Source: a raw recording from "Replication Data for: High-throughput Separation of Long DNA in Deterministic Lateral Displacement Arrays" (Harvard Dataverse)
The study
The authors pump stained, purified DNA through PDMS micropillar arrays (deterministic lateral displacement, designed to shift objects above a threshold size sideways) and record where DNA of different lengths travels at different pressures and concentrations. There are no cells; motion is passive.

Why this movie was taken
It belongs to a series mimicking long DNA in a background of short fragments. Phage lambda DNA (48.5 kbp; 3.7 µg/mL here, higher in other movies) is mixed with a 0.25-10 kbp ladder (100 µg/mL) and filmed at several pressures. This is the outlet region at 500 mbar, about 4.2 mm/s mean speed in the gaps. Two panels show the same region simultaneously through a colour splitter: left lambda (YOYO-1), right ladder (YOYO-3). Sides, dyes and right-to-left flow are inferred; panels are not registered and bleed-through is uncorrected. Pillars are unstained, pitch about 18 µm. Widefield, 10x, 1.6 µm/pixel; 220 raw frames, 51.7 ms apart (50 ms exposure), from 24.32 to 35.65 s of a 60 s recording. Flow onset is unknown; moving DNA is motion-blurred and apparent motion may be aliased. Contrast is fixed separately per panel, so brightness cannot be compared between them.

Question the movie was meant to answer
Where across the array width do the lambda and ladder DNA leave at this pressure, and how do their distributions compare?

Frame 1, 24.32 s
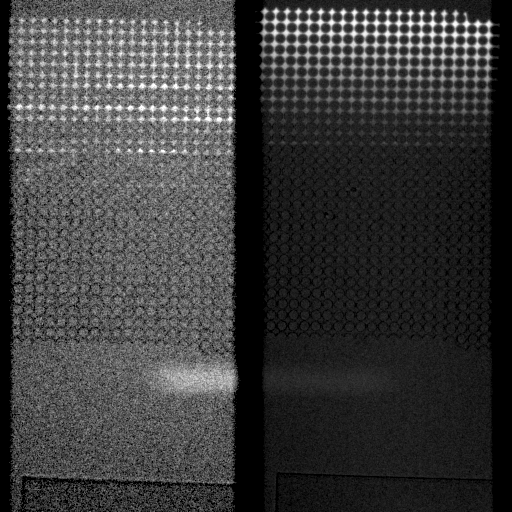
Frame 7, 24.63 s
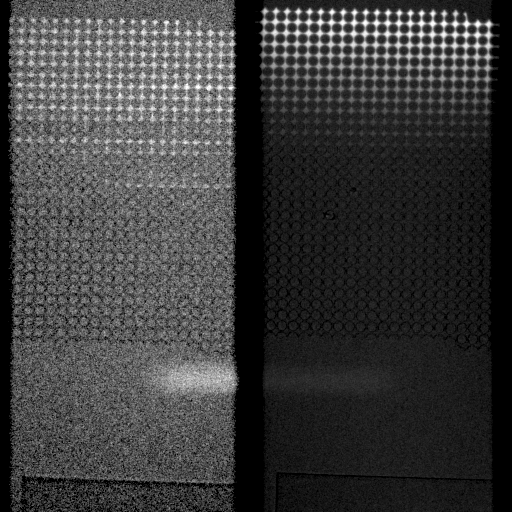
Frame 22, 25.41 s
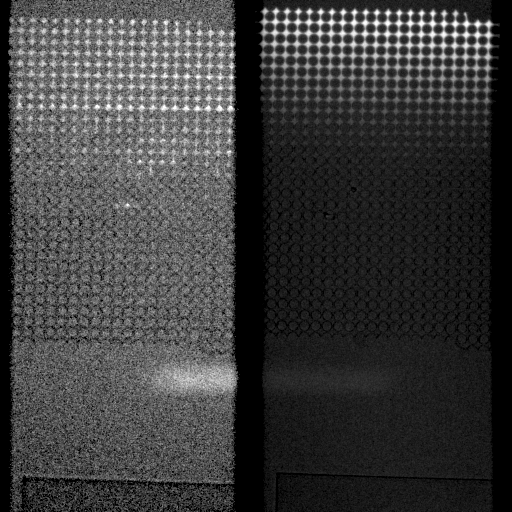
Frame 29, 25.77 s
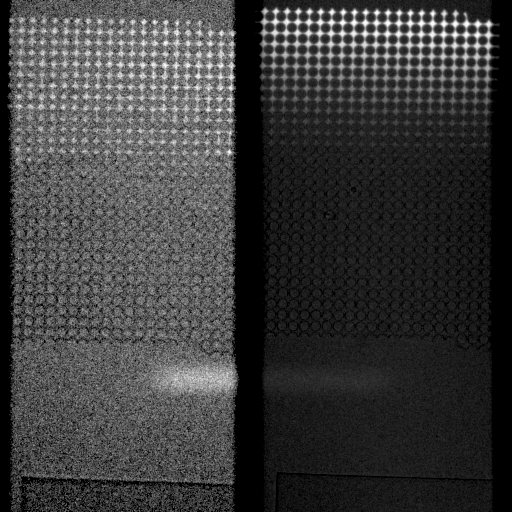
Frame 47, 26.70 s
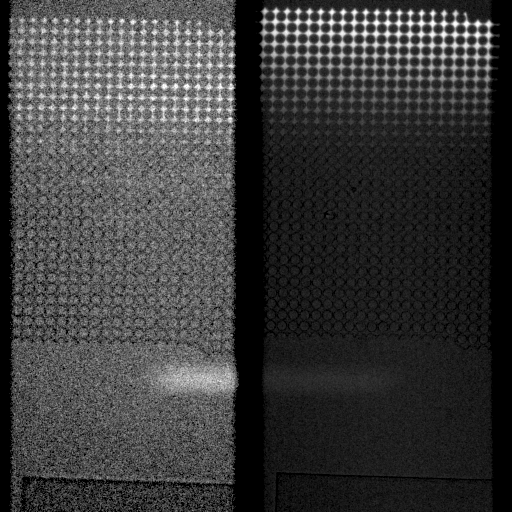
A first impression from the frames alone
Strong lambda bursts are confined to the inner half of a nearly flat average distribution. Seen: averaged lambda is near-level to about lane nine, but the conspicuous trains run in lanes six to thirteen (for example 24.32, 28.72, 30.27, 34.20 and 34.72 s). Lanes one to five stay comparatively even. If bunching only reflected uneven feeding, outer lanes carrying similar mean signal should burst too. Inference: bunched or larger DNA may be displaced further, so the array sorts clusters from single coils, with the average hiding two populations. Steady ladder bleed-through in the outer lanes could instead mask bursts there.

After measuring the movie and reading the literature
DNA bursts appear only in displaced lanes
In two movies of dilute long DNA being pushed sideways by a pillar array, the long-DNA channel is almost steady in the lanes beside the feed wall but comes in separate moving packets in lanes further across, although the average brightness looks similar; an unmeasured part of the steady light may come from the short DNA in those lanes.

Two limits come first. How much ladder light enters the lambda panel could not be measured, and no inlet or lambda-alone outlet movie was available. What the bursts are made of, and where they form, is therefore untested.

The array pushes long molecules sideways, away from the wall where the sample enters. The first reader saw that the lambda panel is nearly level on average over nine lanes, yet flashes only in lanes six to thirteen. The contrast is real, though a steep gradient rather than a confined zone. With camera noise removed, lanes 2-4 fluctuate by 3-4% of signal above blank and lanes 9-12 by 19-26%; bootstrap ranges of absolute fluctuation do not overlap, and both halves of the excerpt agree. Bursts planted in lane 3 are recovered. Packets travel with the flow and neighbouring lanes are almost uncorrelated, so a shared feed or lamp pulse is excluded.

The pattern appears in 2 of 2 opened dilute movies with displaced lambda: at 200 mbar the near rows are quiet and rows 9-17 burst. In the one dilute movie without displacement, 2000 mbar, near rows fluctuate at 10-17% after flicker removal, whereas binning 500 mbar to similar fluid averaging gives 1.7-2.5% in lanes 2-4. Bursting thus follows lambda's reported position. The two concentrated movies do not help: both panels fluctuate alike.

The inference is less secure. The ladder is 27 times more abundant and brightest in the quiet lanes. If as much as 0.43 of its signal leaks across, lanes 3-5 rise to 14-20% against 23-29% in lanes 9-12. Steady added light can make a lane with little lambda look as bright as one with much. Against this reading, a several-fold to tenfold difference in variance-to-mean survives the largest correction at both 500 and 200 mbar, and it is nearly uniform at 2000 mbar, where the fit is fragile. Some real difference in graininess remains.

I put 60% on bursts marking lanes of displaced intact lambda with ladder light levelling the average, and about 30% on sorting of clusters from single coils as the main cause. Compact objects at the far edge at 200 mbar favour clusters; the lack of a steady rise in burst brightness does not.

The source paper shows time averages for this series, but reports pulsing streams and proposes super-molecules for concentrated DNA. Lane-independent bunching of dilute lambda is a modest extension. Ladder-only and lambda-only movies at 500 mbar, plus an inlet movie, would decide.

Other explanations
Clusters sorted from single coils (first reader), about 30% as the main cause. For: the several-fold residual in variance-to-mean in 2 of 2 dilute displaced movies, against a nearly uniform value over rows 3-8 (.0047-.007) at 2000 mbar where nothing is sorted; compact objects about 2 gaps long run in 200 mbar row 17, 21 detected events; independent, randomly fed molecules should stay Poisson after sorting, and a rough estimate of several hundred lambda per gap per exposure (depth of about 10 um assumed, not read) predicts about 5% against 19-26%. Against: median burst peak does not rise steadily with lane; bursts are a deep modulation of the whole lane rather than rare clumps on a smooth base. Single bright lambda and clumps cannot be separated at 10x.
Waves or bunching created in the array (viscoelastic): can combine with either. For: packets 100 um or more long, flow above 1 mm/s. Against: C/C* about 0.07 and no synchrony between lanes. Not testable without an inlet movie.
Uneven feed: a shared pulse is excluded by the lane correlations; clumps already present in the feed are not.
Wobble at a steep edge: unlikely in lanes 7-9, which lie on the plateau; may contribute in lanes 10-13 (lanes 10/12 correlation -0.23) and at 3000 mbar.
Noise, saturation, display or flicker: rejected.

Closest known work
Nearest: PMC9611613 (opened, the source): same device; stream pulsing and the super-molecule idea, for concentrated DNA. Left as new: that in dilute lambda the packets are lane-specific, uncorrelated between lanes, and absent from near lanes of similar mean brightness.
PMC10603618 (opened, passages): waves of lambda above overlap concentration in triangular-pillar arrays; device-wide, unlike here.
PMC10893274 (opened, passages): lambda at 400 ug/mL, waves in quadratic and hexagonal arrays; concentrated, unlike here.
PMC3799460 (opened, passages): YOYO equilibrates very slowly on DNA, faster with salt and heat; makes dye transfer possible but probably limited; says nothing about arrays.
Searches for DLD of clusters and of DNA clumps gave no DNA case by title and abstract; none of those was opened.

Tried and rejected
Raw variance replaced by neighbour-gap covariance. Saturation, repeats, drift and flicker checked. Shared feed pulse: no zero-lag correlation; lagged hand-over between lanes weak (up to 0.27) with no consistent direction. Estimating k by left/right temporal regression failed: shared fluctuations are dominated by lambda seen in the ladder panel, about 0.10-0.16 of lambda fluctuation in lanes 6-12. Burst brightness against lane showed no clean clump population. Time binning tested because 2000 mbar averages over more fluid: it lowers 500 mbar near-lane values further, so averaging does not explain the pressure difference. At 2000 mbar the fitted lane slope was at the search limit (-0.04; lane peaks suggest about -0.025), so boxes are off-centre by 1-2 pixels toward the ends, and a bright fixed blob was masked; its maximum-k result is fragile. Projection and excerpting: widefield sums over depth, which would dilute bursts equally in all lanes; the 11 s excerpt cannot create the contrast, which holds in both halves, but slower changes are untested.

